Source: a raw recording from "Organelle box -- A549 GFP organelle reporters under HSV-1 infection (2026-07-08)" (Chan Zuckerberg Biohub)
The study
Live A549 human lung adenocarcinoma cells, each well carrying one GFP organelle marker, are left uninfected or infected with mCherry-tagged herpes simplex virus 1 at MOI 3 and imaged by spinning-disk confocal every 3 h.

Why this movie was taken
It is one of 18 uninfected control fields (wells A3, D3) with this marker, for comparison with 32 infected fields (wells B3, C3). It was not chosen for its content and may be uneventful. Four panels show one field: top left, GFP-TOMM70 (mitochondrial outer membrane), maximum projection, perhaps not the cells' whole depth; top right, label-free phase reconstructed from brightfield, one plane; bottom left, the viral mCherry channel, one plane, with no virus added here; bottom right, Hoechst (DNA), one plane. Seven frames at 0, 3, 6, 9, 12, 15 and 18 h after virus was added to the infected wells; 0.351 µm per pixel. Contrast is fixed, with gamma 0.7 for fluorescence; the brightest parts can saturate. Bleaching, drift and focus are uncorrected, and cells can move, divide or detach unseen between frames. Fields of one well may overlap and are not independent replicates.

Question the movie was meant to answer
Without virus, what happens, if anything, to mitochondria, nuclei, cell shape and cell number over 18 h under these imaging conditions?

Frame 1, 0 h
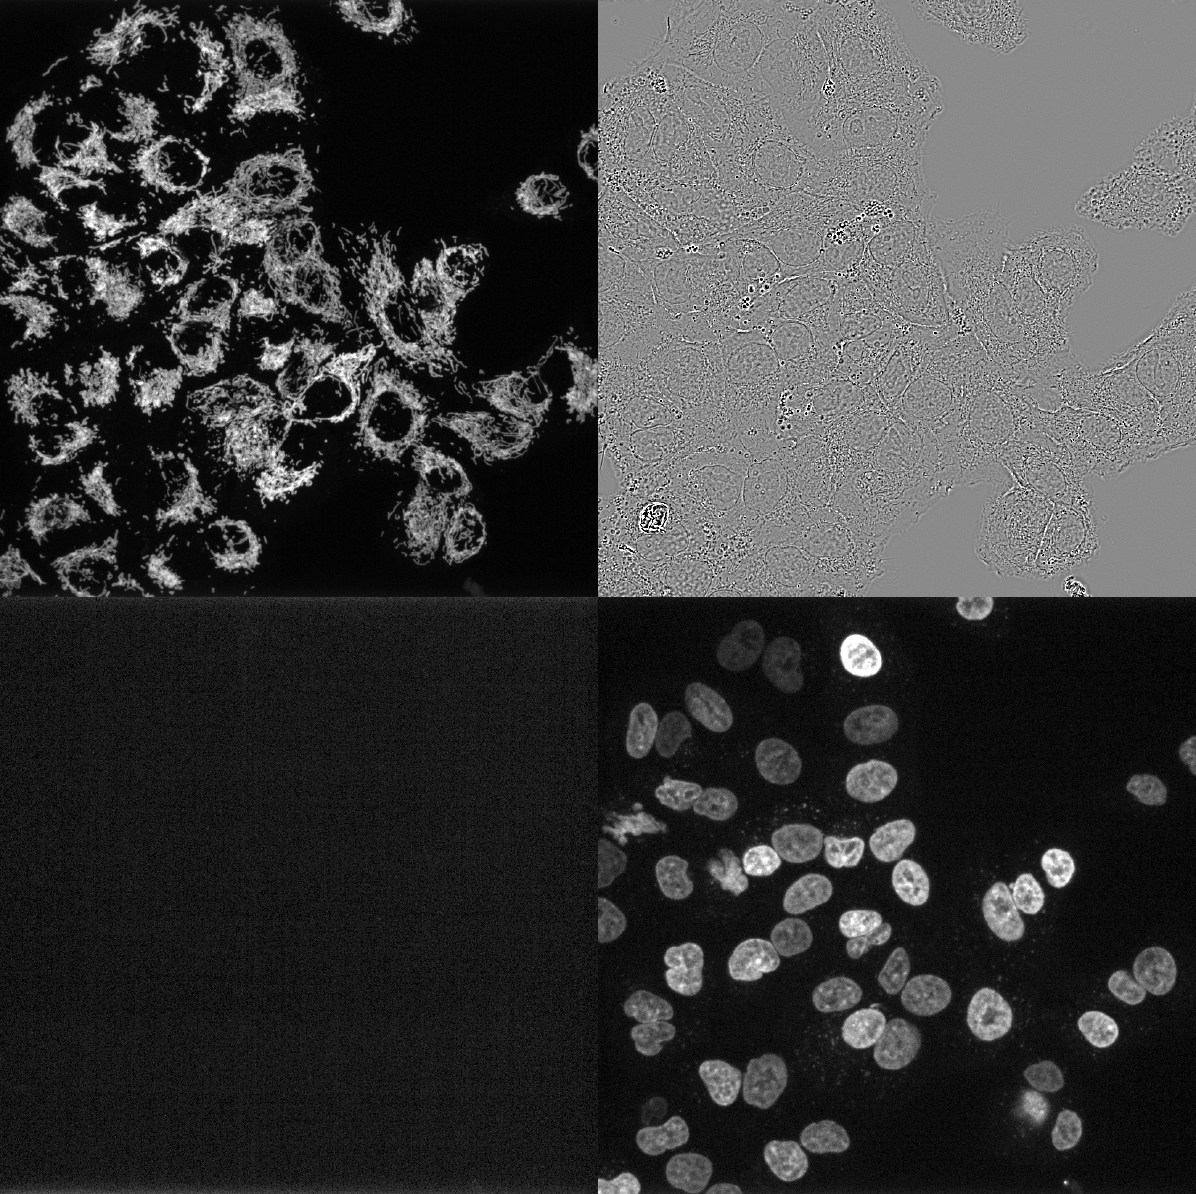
These A549 cells, an epithelial line from a lung adenocarcinoma, grow as a flat sheet and crawl into free space at its margins. GFP-TOMM70 marks the outer mitochondrial membrane, where TOMM70 is an import receptor for newly made proteins. The mitochondria normally make ATP, travel on microtubules, and constantly fuse and divide, so their shape reflects both metabolism and stress. HSV-1 is known from other work to remodel mitochondria and nuclei. This virus-free field asks what growth, crowding and repeated imaging do on their own.

The culture looks largely healthy and is not yet confluent: a cohesive sheet ends at a lobed edge beside bare substrate, with a few separate cells beyond it. Most cells hold threadlike mitochondria around the nucleus. Several edge cells spread theirs into long, resolvable filaments, while many interior cells gather them into dense caps on one side, probably because crowding leaves them less spread. Most nuclei are smooth interphase ovals, some indented or lobed, with uneven Hoechst signal that may reflect DNA content, dye uptake or focal depth. Two ragged chromatin masses in the crowded interior could be mitotic or abnormal nuclei; one frame cannot decide. A rounded, refractile cell with faint Hoechst may be dying or sitting above the sheet. The mCherry channel shows only background, as expected without virus.

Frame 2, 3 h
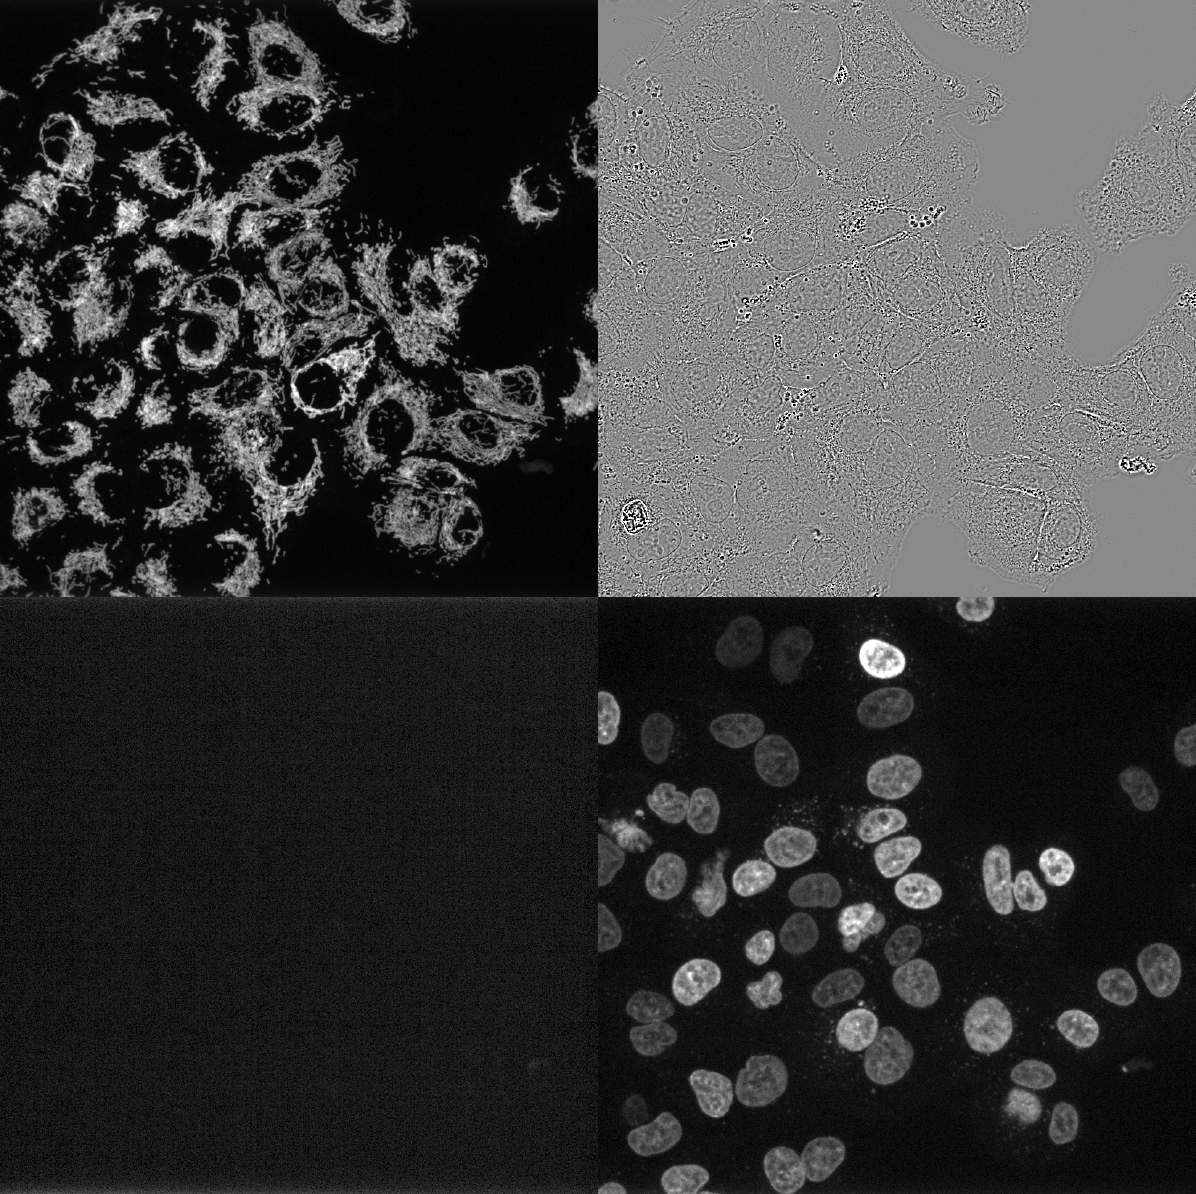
The sheet stays motile and cohesive, and its mitochondrial networks are rearranging as cells change shape, with no general collapse or fragmentation. Along the upper margin a cell advances into bare substrate with its mitochondria and nucleus, and the lower gap narrows. Near that gap, an edge cell has spread a dense mitochondrial cap into long filaments toward the free space, consistent with transport along microtubules as it spreads, although fusion could contribute. Most interior caps persist in modified form.

The cells are also dividing. In the crowded interior, one large nucleus has been replaced by two small ones, and its single mitochondrial cap by two compact patches, so a mitosis was almost certainly completed between frames. The neighbouring deeply notched nucleus is now a large smooth oval, so its lobing was shape rather than damage.

The ragged chromatin masses remain after 3 h, one now elongated, so ordinary mitosis, usually about an hour, is unlikely. Both lie where mitochondria still form intact threads, which argues against dead-cell chromatin; misshapen nuclei or nuclei partly outside the focal plane fit better. The rounded cell persists without resolving its fate. A drifting refractile fragment glows faintly in all three fluorescence channels, probably autofluorescent debris rather than virus.

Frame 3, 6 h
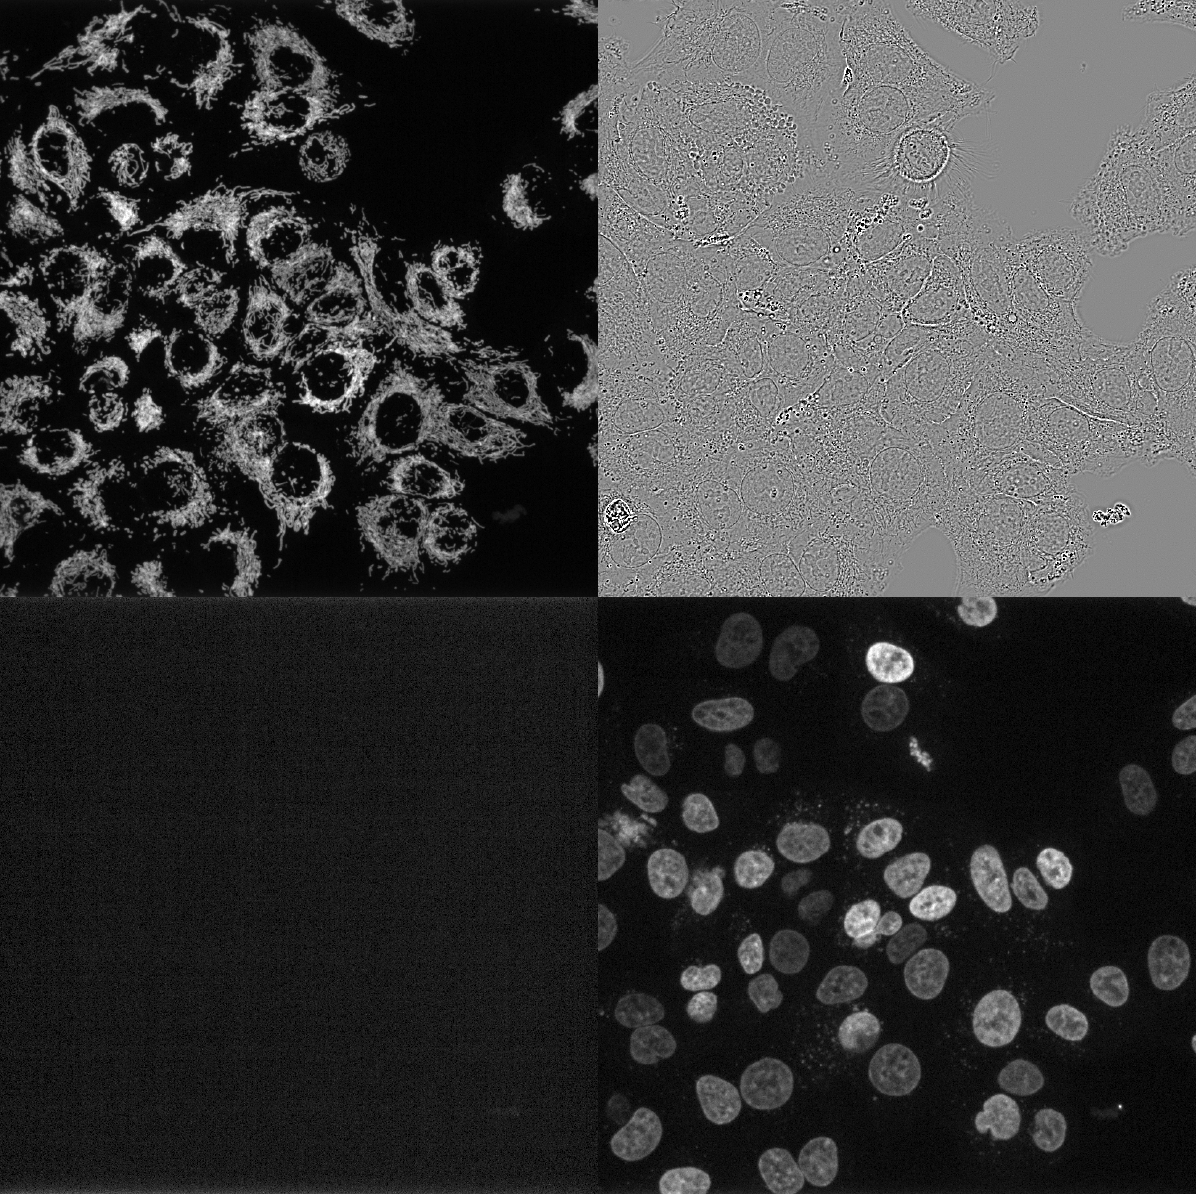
The uninfected sheet is actively dividing. At the upper margin, an edge cell that was flat at 3 h has rounded up, and fine retraction fibres radiate from it to the substrate. Its chromatin is condensed into a narrow, irregular bar, consistent with metaphase or late prometaphase. Its mitochondria, filamentous before, are now short pieces surrounding a central zone free of mitochondria, where the chromatin lies. In other cells, mitotic CDK1 activates the fission protein DRP1, which helps share mitochondria between daughters (PMC8595210), so this fragmentation is probably normal rather than stress.

In the interior, two single nuclei have each given way to a pair of small nuclei with compact mitochondria, almost certainly daughters of divisions completed between frames; a third, dimmer pair is a probable case. Most interphase networks remain threadlike, and mCherry stays at background.

One lobed nucleus is now smoother, and a blurred one near the lower edge shows a clear indented outline, so some apparent abnormality was shape or focus; the two ragged masses persist.

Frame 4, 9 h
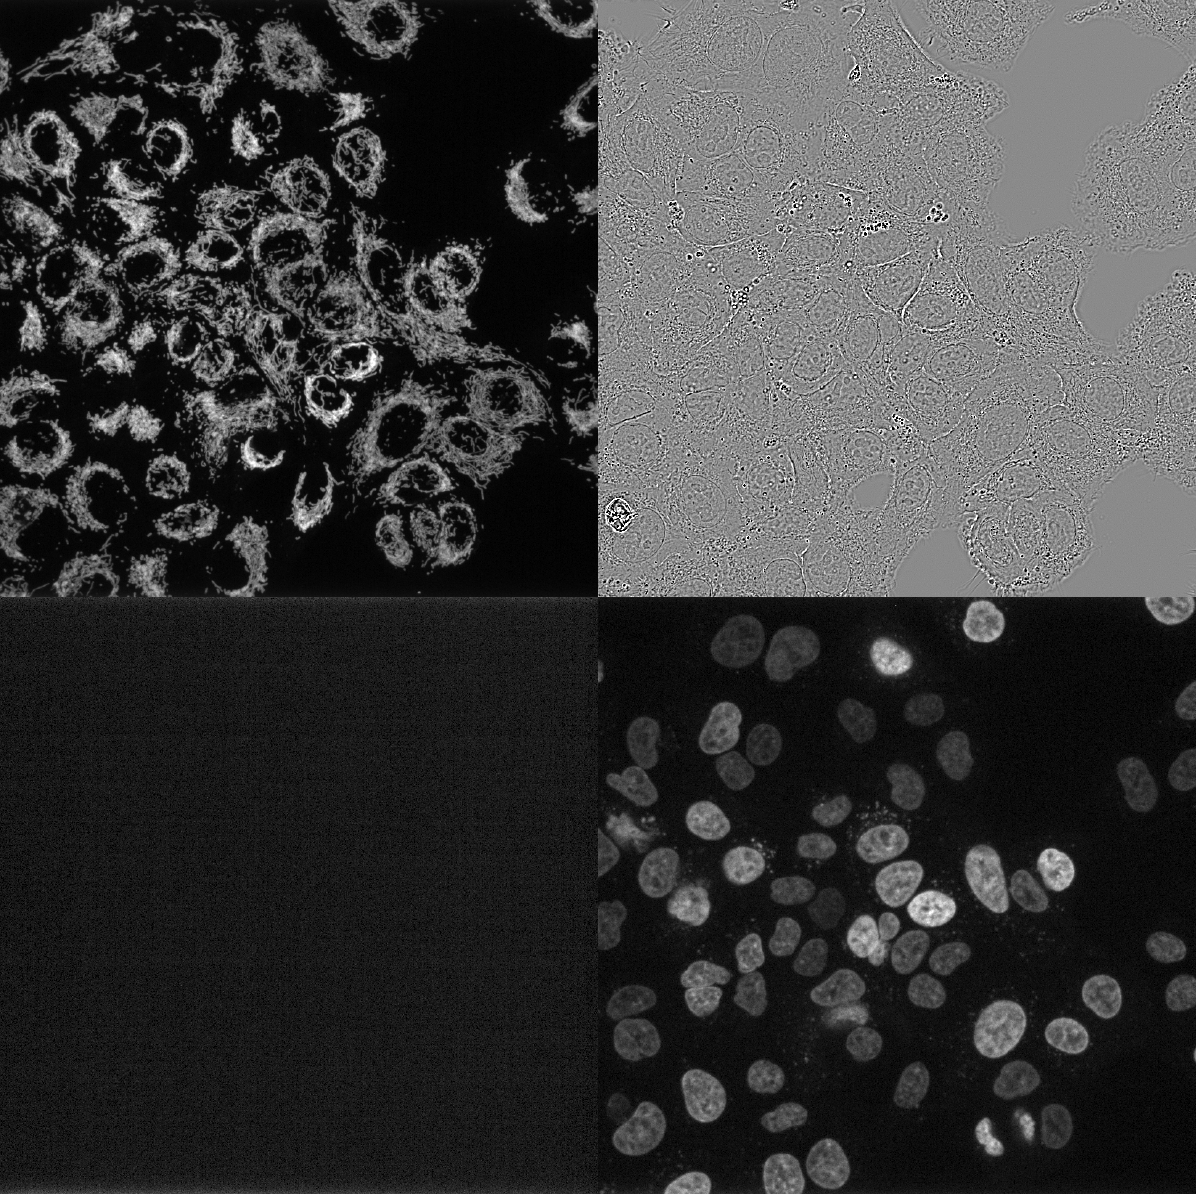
Proliferation dominates this interval. The cell that was at metaphase on the upper margin has almost certainly completed mitosis: two flattened cells with oval nuclei now occupy its place, and the margin has advanced into bare substrate. Their mitochondria are threadlike again, so the earlier fragmentation was reversible, probably through renewed fusion as CDK1 activity fell. The interphase nucleus beside it has apparently also become a pair, with mitochondria gathered into compact patches.

In the interior, the two cells with the brightest TOMM70, lying one below the other, have each been replaced by two smaller, equally bright cells with small nuclei. This is strong evidence of two divisions with inherited reporter level. Another large nucleus in the lower half has probably divided too, so nuclei are more numerous and smaller.

At the lower edge, two condensed, separated chromatin masses, each with its own mitochondria, fit late anaphase or telophase. They probably come from the indented nucleus seen there at 6 h, which was therefore mitotically competent.

A small gap has opened beside the lower bright daughters, perhaps as dividing cells pulled away. The interior ragged mass now looks like a compact, blurred nucleus ringed by mitochondria, while the far-side one persists; mCherry remains at background.

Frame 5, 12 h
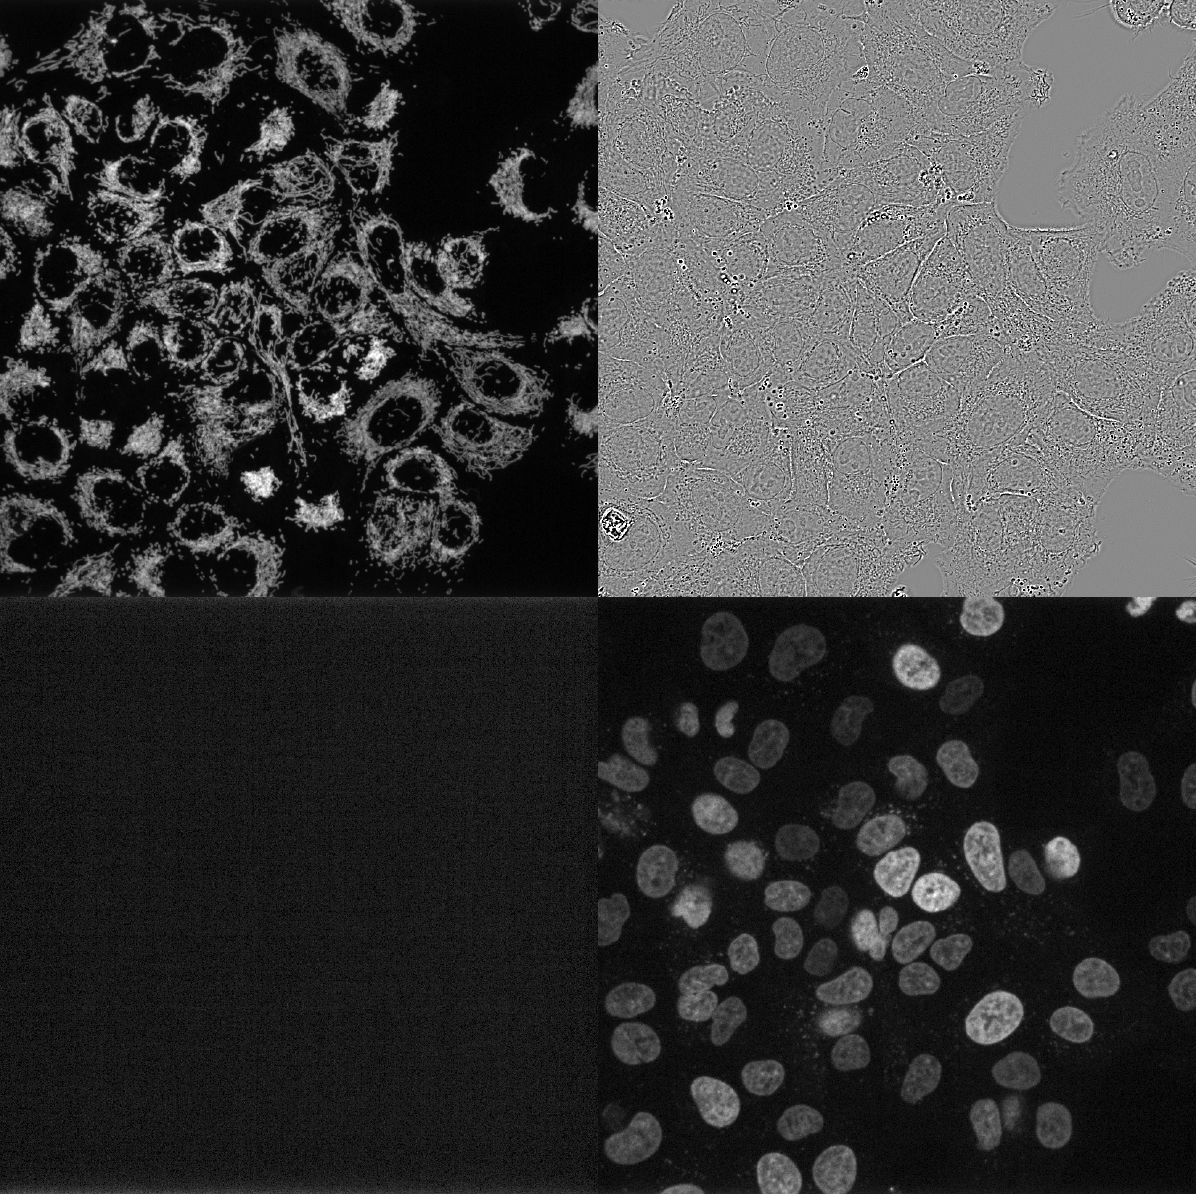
The uninfected sheet keeps dividing and closes its open spaces. At the lower edge, the telophase cell has left mitosis: one daughter has a smooth interphase nucleus, while the other is only a dim blur, probably out of the focal plane. In the upper interior, a bright nucleus has become two small ones with separate mitochondria, almost certainly a completed division. Two rounded cells at the far upper corner, each with condensed chromatin, fit late mitosis of the large-nucleus cell seen there at 9 h.

The small gap has sealed and cells have spread into the lower free space, so the sheet stays motile while becoming denser; bare substrate is down to about a tenth of the field. In the four daughters of the two brightest-TOMM70 cells, perinuclear rings and crescents have contracted toward one side as shorter pieces or dense patches. The less bright pair at the upper margin also holds compact patches, so compaction may belong to newly divided or crowded cells, with some fission possible. A nearby stretched cell instead aligns long filaments in a narrow bundle, so there is no general fragmentation.

Some misshapen nuclei persist. The far-side ragged mass is reduced to scattered specks, while mitochondria there remain intact, so its nucleus may have left the focal plane. mCherry remains at background.

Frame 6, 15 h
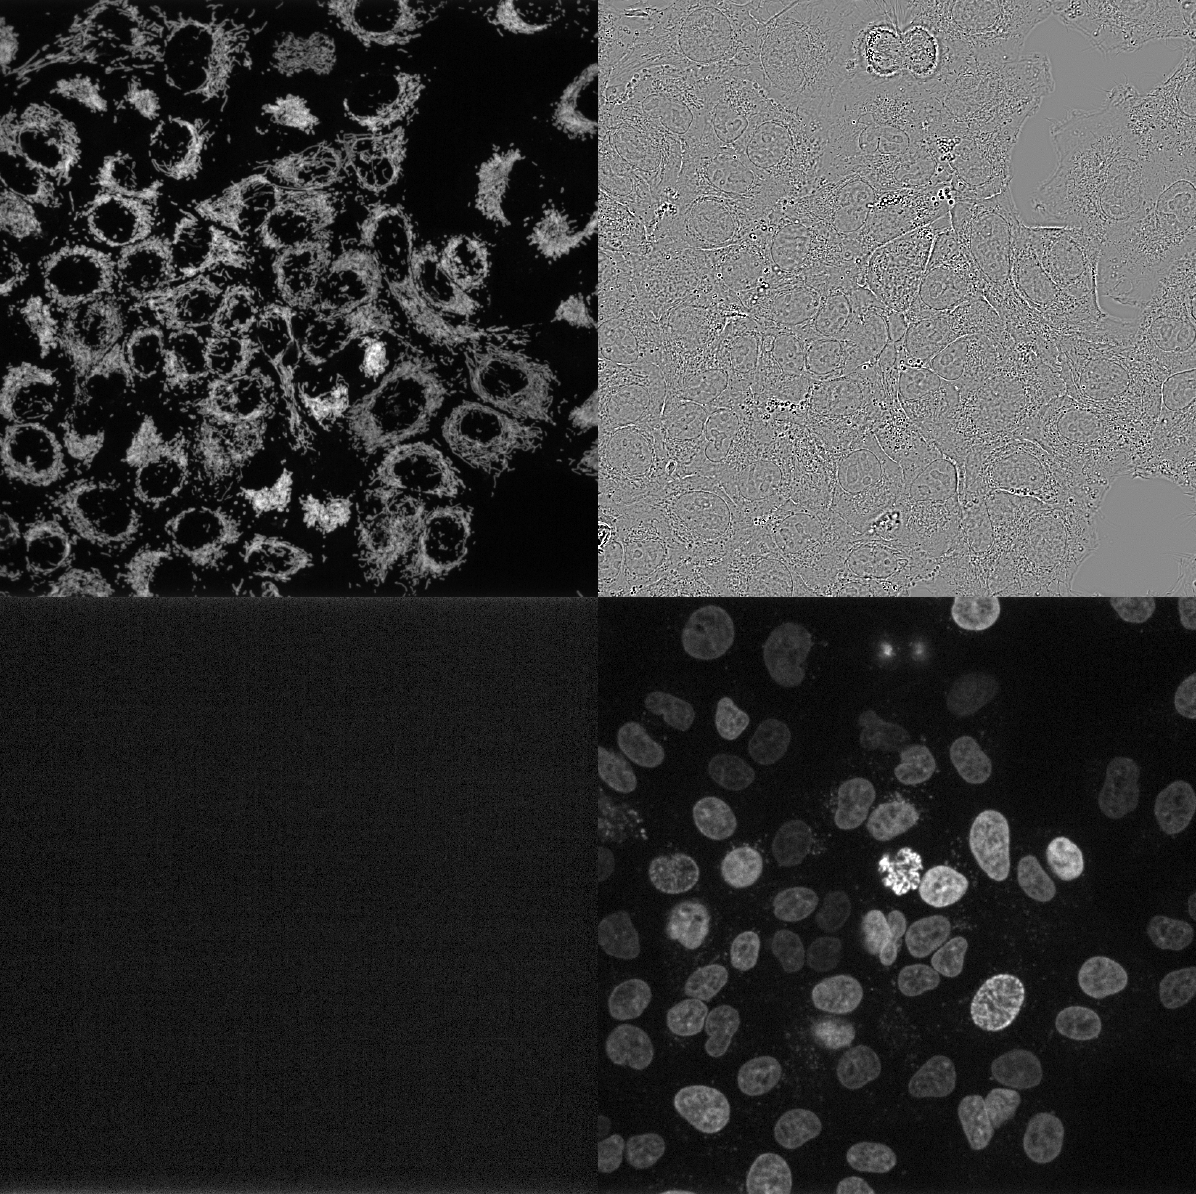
The uninfected cells keep cycling, and several stages of mitosis are now visible. Near the upper margin, a bright interphase nucleus has given way to two small condensed chromatin masses inside paired, rounded cells still joined at a narrow waist, so this cell is in late telophase or cytokinesis. In the interior, one nucleus has condensed into bright clumps and threads, fitting late prophase or prometaphase, and its mitochondria are shorter. A large nucleus near the lower gap is coarsely textured, perhaps early prophase, with its mitochondrial network still extended. At the lower edge, two large nuclei have probably each become a smaller pair.

The far-corner rounded cells appear to have flattened, and the blurred daughter now shows an oval nucleus, supporting the earlier focus explanation. Cells also narrow the upper gap.

Across the field, mitochondrial pieces are about as long as at 12 h, so a denser, cycling sheet has not fragmented its network. Short pieces belong to particular mitotic or crowded cells, the bright-TOMM70 daughters stay compact, and long filaments persist elsewhere.

The interior mass that was ragged at first is now a round, mottled nucleus ringed by mitochondria, evidently a living cell. The far-side one remains only scattered specks beside intact mitochondria. mCherry remains at background.

